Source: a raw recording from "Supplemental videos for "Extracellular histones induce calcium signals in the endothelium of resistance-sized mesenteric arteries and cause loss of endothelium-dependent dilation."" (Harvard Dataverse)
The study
The authors image Ca2+ in the endothelium of resistance-sized mesenteric arteries opened flat (en face), exposed to histones or to the TRPV4 channel agonist GSK1016790A (GSK101), with or without prior depletion of intracellular Ca2+ stores by cyclopiazonic acid. They also examine endothelium-dependent dilation.

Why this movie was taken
It is the recording with 100 nM GSK101 and no store depletion, one of five representative videos; no untreated control was deposited. The live third-order artery is from a Cx40-GCaMP-GR mouse, whose endothelium carries a GCaMP-mCherry sensor. Green is GCaMP (brighter when intracellular Ca2+ is higher), red is Ca2+-insensitive mCherry, yellow is overlap. Single panel, 186 frames about 0.65 s apart, 0 to about 120 s. The agonist is present, but its time of addition is unknown, so a pre-drug baseline cannot be assumed. Scale unknown. Each source frame averages 10 images of 30 ms, and pairs of frames were averaged again, so very brief events are blurred. The video is compressed and contrast-adjusted; brightness is not comparable between movies.

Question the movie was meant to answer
In the presence of a TRPV4 agonist, does endothelial Ca2+ change over two minutes, and if so in which cells, where within them, and with what timing?

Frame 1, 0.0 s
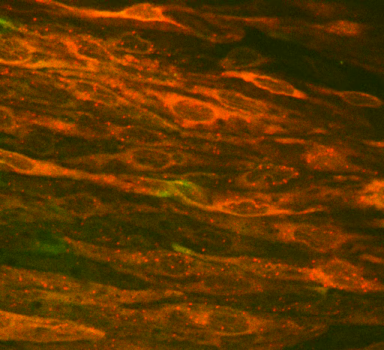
This is the inner lining of a resistance artery: a single sheet of thin endothelial cells, elongated along one shared axis, presumably that of blood flow. In other arteries of this type, endothelial Ca2+ rises either through release from the ER via IP3 receptors or through entry across the plasma membrane, including through TRPV4. A few open TRPV4 channels can produce a confined "sparklet", often at projections toward smooth muscle, where nearby Ca2+-activated K+ channels hyperpolarise the cell and relax the vessel. GSK101 opens TRPV4 directly, and here the stores are intact, so entry and any release it triggers could both contribute.

At this moment most cells appear to hold low Ca2+: mCherry dominates their cytoplasm and outlines dimmer oval nuclei, with sensor level varying from cell to cell. The mCherry puncta are probably sensor accumulated in lysosomes rather than Ca2+ events. GCaMP stands out in only a few places: part of a slender cell near mid-field, the tapered tip of a cell below it, and a diffuse patch in a cell with little mCherry. These could be local Ca2+ elevations already under way. One frame cannot separate them from steady differences in sensor, nor attribute them to the drug.

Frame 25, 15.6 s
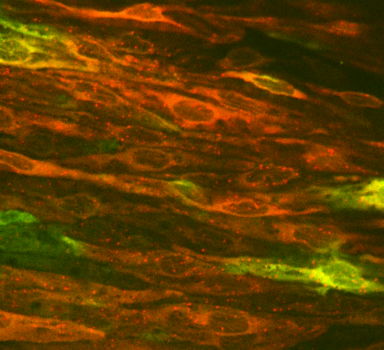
Individual endothelial cells are now firing large Ca2+ rises, each on its own schedule. In the cell toward the lower right, GCaMP rises weakly beside the nucleus by 5.2 s, then floods the cell body by 7.8 s. Over the next 5 s the rise travels out along the tapered arm, while the body stays high. This local start, abrupt jump and spread suggest an entry signal amplified by IP3-receptor release from the intact stores, though widespread TRPV4 entry could also contribute.

A cell at the upper left first shows a small rise confined to one end, from about 10 to 12 s, which fades. A larger rise then begins at the opposite margin at 12.6 s and reaches the body by about 14 s, so the first site apparently did not trigger the second. Another cell at the right edge fires after 13 s, while a cell between it and the first responder stays low, which argues against a simple wave passing through every neighbour.

The mid-field patch fades and returns, the arm tip seen at the start goes dark, and the pointed tip of a different, lower-left tapered cell brightens, fades and returns by about 13 s. These were local Ca2+ events, not fixed sensor differences. mCherry shows no matching jumps. Most cells remain quiet; without a baseline, GSK101's share is unknown.

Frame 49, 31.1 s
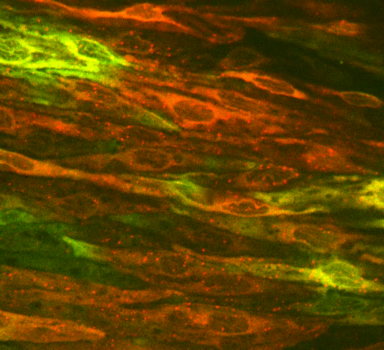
The upper-left endothelial cell is now spiking repeatedly. Its GCaMP surges throughout by 20.8 s, falls over the next 5 s, then reappears at 25.9 s as a confined bright patch along one side and fills the cell by 28.5 s. A local start, whole-cell jump and partial recovery fit a trigger amplified by IP3-receptor release, with Ca2+ cleared between spikes; TRPV4 entry could supply the trigger or help refill the stores, but neither is shown.

By 31.1 s an adjoining cell has fired too, outlining its nucleus. That order suggests coupling, perhaps through gap junctions, though coincidence is possible.

Other cells behave differently. The lower-right responder keeps a raised body for over 20 s while its arm flickers and fades, perhaps because entry there offsets clearance. The right-edge cell's signal extends along its length and persists. The slender mid-field cell keeps a raised patch on one process while the cytoplasm around its nucleus stays low, and the lower-left tapered cell keeps a raised tip; both look like local signals that have not reached the threshold for a whole-cell rise. The previously quiet cell between the two right-hand responders now shows a modest rise, mainly at one end. More cells are active, but many remain quiet.

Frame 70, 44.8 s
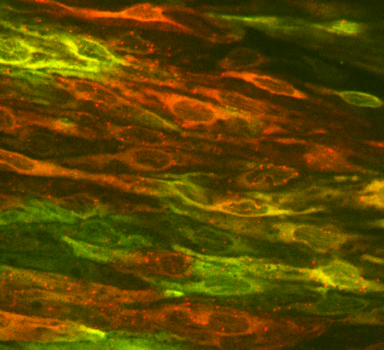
More endothelial cells have joined in, and Ca2+ now takes several forms in the same sheet. In the lower-left tapered cell, whose tip had stayed raised, a GCaMP front runs down the arm from 32.1 s, stops at the nucleus by 33.9 s and clears over about 7 s. Such a regional event probably reflects local entry or limited ER release that failed to become regenerative.

The mid-field slender cell shows the opposite outcome: its processes are raised on both sides of the nucleus, then the perinuclear body floods by 37.6 s and has largely recovered by 44.8 s, as expected if a local trigger recruits IP3-receptor release. The cell between the two right-hand responders peaks next, near 40 s.

The lower-right responder's arm surges at 34.4 s, fades, and surges again near 41 s over a raised body; at 43.3 s a cell beneath that arm fires, so coupling is possible. The upper-left pair stops spiking and holds a slowly declining plateau, consistent with sustained entry. Distant cells also start independently, including the tip of the lowest left cell at 43.5 s, which favours scattered initiation over one tissue-wide wave.

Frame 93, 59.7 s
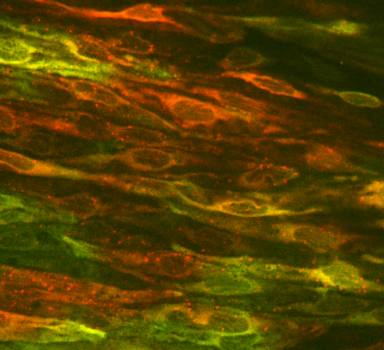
Brief Ca2+ spikes now recur against long-lasting elevations, so release and clearance evidently work at different balances in different endothelial cells. The lower-left tapered cell, whose first rise stopped at its nucleus, now fires throughout: the front starts in the arm at 47.0 s and passes the nucleus by 47.8 s, as if release there has become regenerative. The cell beneath the lower-right responder's arm loses most of its signal within 2.6 s and is raised again by 59.7 s, whereas the responder's body stays high. The upper-left pair diverges: one member returns to low Ca2+ by about 52 s while the other holds its plateau, so their apparent coupling did not equalise Ca2+.

At the lower left, one strip of endothelium flares at 47.4 s; an adjacent strip and the cell below follow by 51.2 s and mostly fall by 54.5 s, leaving that lowest cell's tip raised. Near mid-field, a cell with an indented nucleus fires at 49.3 s, before the slender cell beneath it at 50.7 s. A cell along the bottom edge joins after 56 s. Such sequences allow local coupling, though independent firing remains possible. The rapid recoveries fit pulsed IP3-receptor release; persistent elevations probably reflect continued entry, but TRPV4's contribution is unresolved.

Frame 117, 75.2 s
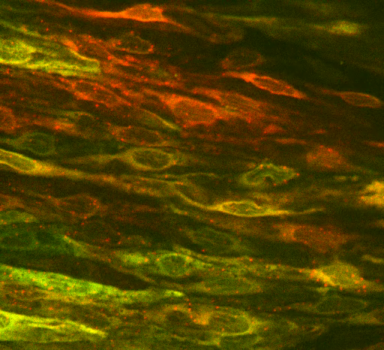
Ca2+ spiking now passes in order through groups of cells. A left-edge cell fires at 62.0 s, two upper-left neighbours by 64.5 s, the large central cell at 65.1 s, and its neighbour and a slender cell farther along by 66.3 s; nearly all recover by 72.6 s. As they fade, a second group just below fires: one left-hand cell and the near end of a long cell by 69.6 s, then an oval cell by 71.4 s. These orders fit cell-to-cell spread, probably through gap junctions carrying Ca2+ or IP3, though a shared stimulus with staggered delays is possible.

A third sequence runs twice. The cell beneath the lower-right responder's arm fires at 59.4 and 71.2 s; each time the tapered cell lights within 0.5 s at its adjoining end, and the front crosses its nucleus into the arm, opposite to its earlier direction. A strip's tip beside them lights too, and the second time the whole strip follows by 73.8 s.

The indented-nucleus cell spikes at 62 and 72.6 s; intervals of 13 and 11 s suggest a release, clearance and refilling cycle, which TRPV4 entry could help sustain. In the lowest left cell, the lingering elevation at its tip expands through the cell by 62.9 s and persists, as if local Ca2+ crossed a release threshold.

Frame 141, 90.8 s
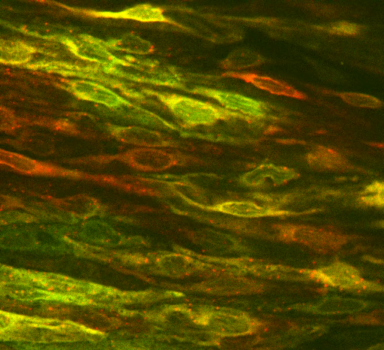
The endothelium now repeats its lower sequence and mounts a second response in the upper group. The cell beneath the lower-right responder's arm fires at 84.7 s; the tapered cell follows from its adjoining end at 85.5 s to its arm at 86.5 s, and the upper lower-left strip from its tip at 85.4 s to its far part at 87.9 s. The same order recurs about 13.5 s after its last run, which strengthens the case for gap-junction spread, with IP3-receptor release, clearance and refilling setting the interval and TRPV4 entry possibly sustaining it. The lower strip has only a partial rise at 82 s, then fires along its length between 88 and 90.6 s, so the two strips are not phase-locked. The indented-nucleus cell fires again after about 16 s.

The upper group takes a different order from its first response. An oval cell and the uppermost cell fire at 84.6 and 85.5 s, then the cell below by 86.2 s, an upper-left cell at 87.1 s, the central cell at 89.8 s, and only at 90.5 s the upper-left cell that had led before. A small patch beside the central cell stays raised from about 82 to 89.5 s without filling its cell; it could have primed that cell, but spread was also arriving from the upper left. One slender cell nearby has not joined by 90.8 s. The lowest left cell holds its plateau.

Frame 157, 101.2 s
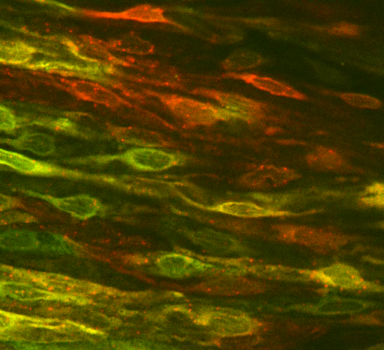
Left-hand endothelial cells just below the upper group are now firing for a second time, about 30 s after their first response, as the upper group recovers. They are still low at 97.9 s. The left edge and the near end of a long cell rise at about 99 s, and by 101.2 s the signal has moved along that cell's arm and filled the oval cell beyond and another below. This within-cell then cell-to-cell order fits regenerative IP3-receptor release with gap-junction spread, though a shared stimulus remains possible. The oval cell's far end had brightened weakly near 94 s without firing, perhaps a subthreshold event.

The upper response ends with the slender cell at 91.3 s and the next cell along at 92.6 s, continuing away from the upper left. Most of that group clears by about 98 s, but a patch beside the central cell persists, consistent with continuing local entry, possibly through TRPV4. The two lower-left strips fire almost together at 97 to 99 s, again without their earlier lag. The tapered cell starts once more at its nuclear end, at 100.4 s, but this time before the cell beneath the lower-right responder's arm, so that neighbour is not its only possible trigger. The lowest left cell keeps its plateau and the mid-field slender cell remains raised.

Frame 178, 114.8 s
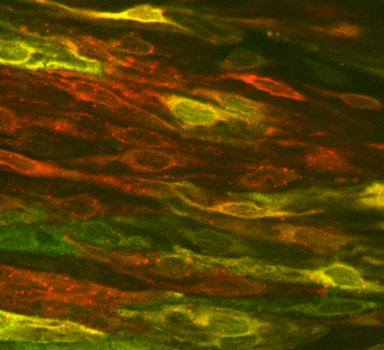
The left-hand response is followed by a staggered wave of Ca2+ spikes across much of the upper and middle endothelium. The large central cell fires at 102.3 s and the indented-nucleus cell at 102.8 s, then two cells nearer the left at 104.0 and 105.4 s, a band above them at 107.7 s, the uppermost cell at 108.1 s and the one below it at 108.7 s. This runs toward the uppermost cells, roughly opposite to the order at 85 to 90 s, so the route is not fixed. Gap-junction spread could follow different paths as cells regain excitability, or cells could answer a shared stimulus with different delays. The slender cell that closed the earlier responses does not fire.

Most spikes last about 5 s at half height, suggesting pulsed IP3-receptor release, though the uppermost cell declines more slowly. The indented-nucleus cell recurs after about 14 s, within its 11 to 16 s range.

The central cell does not clear as before: it dips near 112 s and rises again by 114 s, perhaps because continued entry, possibly through TRPV4, now offsets clearance. Small rises on the right after 113 s come with a matching mCherry rise, so they probably reflect refocusing. The lowest left cell keeps its plateau after a shallow dip.

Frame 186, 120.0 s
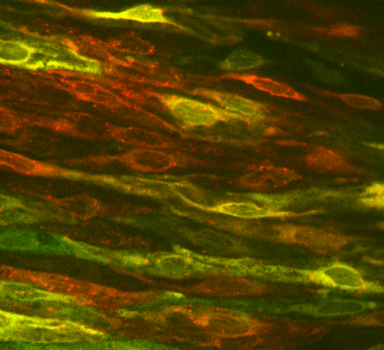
Ca2+ release is now travelling through individual lower-left endothelial cells while other spikes end. In the strip just above the lowest left cell, GCaMP rises at the left end at 117.0 s, and its front moves down the taper by 118.4 s as the starting end dims. Such a moving front fits regenerative IP3-receptor release better than uniform entry. The tapered cell fires again from its nuclear end: the nucleus is outlined by 118.5 s, the arm follows at 118.8 s and the tip by 119.4 s. The cell beneath the lower-right responder's arm, which led this sequence before, stays low, so another contact or an internal site probably supplied the trigger.

Along the long left-hand cell's arm the signal now runs opposite to its earlier spread: the part next to the mid-field slender cell rises by 116.5 s and the front moves back toward the nucleus, which stays low. The slender cell surges over the same seconds, and where these overlapping processes meet their boundary is unclear.

The uppermost cell, which had been declining, rises again by 117 s. The indented-nucleus cell has not fired again after about 17 s, so its rhythm is only approximate. The central and lowest left cells remain raised. Ca2+ thus changed throughout, asynchronously, as spikes, spreading responses and plateaus; without a baseline, TRPV4's share stays unresolved.

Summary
This endothelial sheet behaves as a network of separately excitable cells whose Ca2+ rises sometimes spread to neighbours. At 0 s most cells are low, with a few local elevations. By 15.6 s single cells fire abruptly, and from 31 to 60 s spikes, confined rises and plateaus coexist. Upper cells respond as a group at 62–67 s and 85–93 s, and left-hand cells at 69–72 s and 99–101 s; the last leads into a wave that reaches the uppermost cells by 109 s. At 117–119 s fronts move along lower-left cells while other spikes end.

Local starts, jumps, moving fronts and spikes of about 5 s fit regenerative IP3-receptor release, probably passed between some cells through gap junctions. In a companion artery with depleted stores and the same agonist, rises stayed local: about 18% of the field ever showed a sharp rise, against 79% here. That supports store dependence of the large rises, though each is a single recording. Other mesenteric work finds that TRPV4 entry triggers waves needing stores and IP3 receptors [PMC6692577]. Long plateaus, as in the upper-left cell from 31 s and the lowest left cell from 63 s, suggest entry balancing clearance, but TRPV4's roles are not isolated here.

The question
Partly answered. Endothelial Ca2+ clearly changes with agonist present: GCaMP rises and falls repeatedly without matching mCherry spikes, apart from a small refocusing near 113 s. By 31.1 s the upper-left, lower-right and right-edge cells are raised; by 75.2 s most upper, left-hand and lower-left cells have fired; at 120.0 s the central, lowest left and uppermost cells are high, the last after a fresh rise at 117 s. Rises begin in tips, arms, patches or beside nuclei, and may stay confined or fill the cell. Timing is asynchronous, with some spikes recurring at 11–17 s, group responses at about 24–30 s, and plateaus lasting tens of seconds. Without a baseline, untreated control or addition time, the movie cannot attribute this to GSK101: large spreading rises also occur in the companion histone recording, and carotid endothelium lacking TRPV4 still fires large basal events [PMC7139994].

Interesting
1. The cell beneath the lower-right responder's arm fires at 59, 71 and 85 s, and each time the tapered cell follows within a second from its adjoining end; on the last two a strip follows too. The tapered cell's earlier rises, at 32 and 47 s, ran the other way, and at 100 and 118 s it fired without that lead. It may have several trigger sites, with contact from a neighbour often the first to reach threshold. Order: fairly sure; cause: unsure. Test with local IP3 uncaging and gap-junction block.

2. The upper group's route changes: from the uppermost cells toward the central cell at 85–90 s, but from the central cell toward the uppermost at 102–109 s. Whichever cell recovers or refills first may start the wave. Direction: fairly sure; cause: speculative. Test with longer recordings, shuffled-timing statistics and SERCA inhibitors.

3. A patch beside the central cell stays raised from about 82 to 89.5 s before a group response and persists afterward; by 120 s both cells are raised. It could be an entry site that primes its neighbours, although spread was also arriving from elsewhere. Persistence: moderately sure; priming: speculative. Test with a TRPV4 blocker, Ca2+ removal and store depletion.

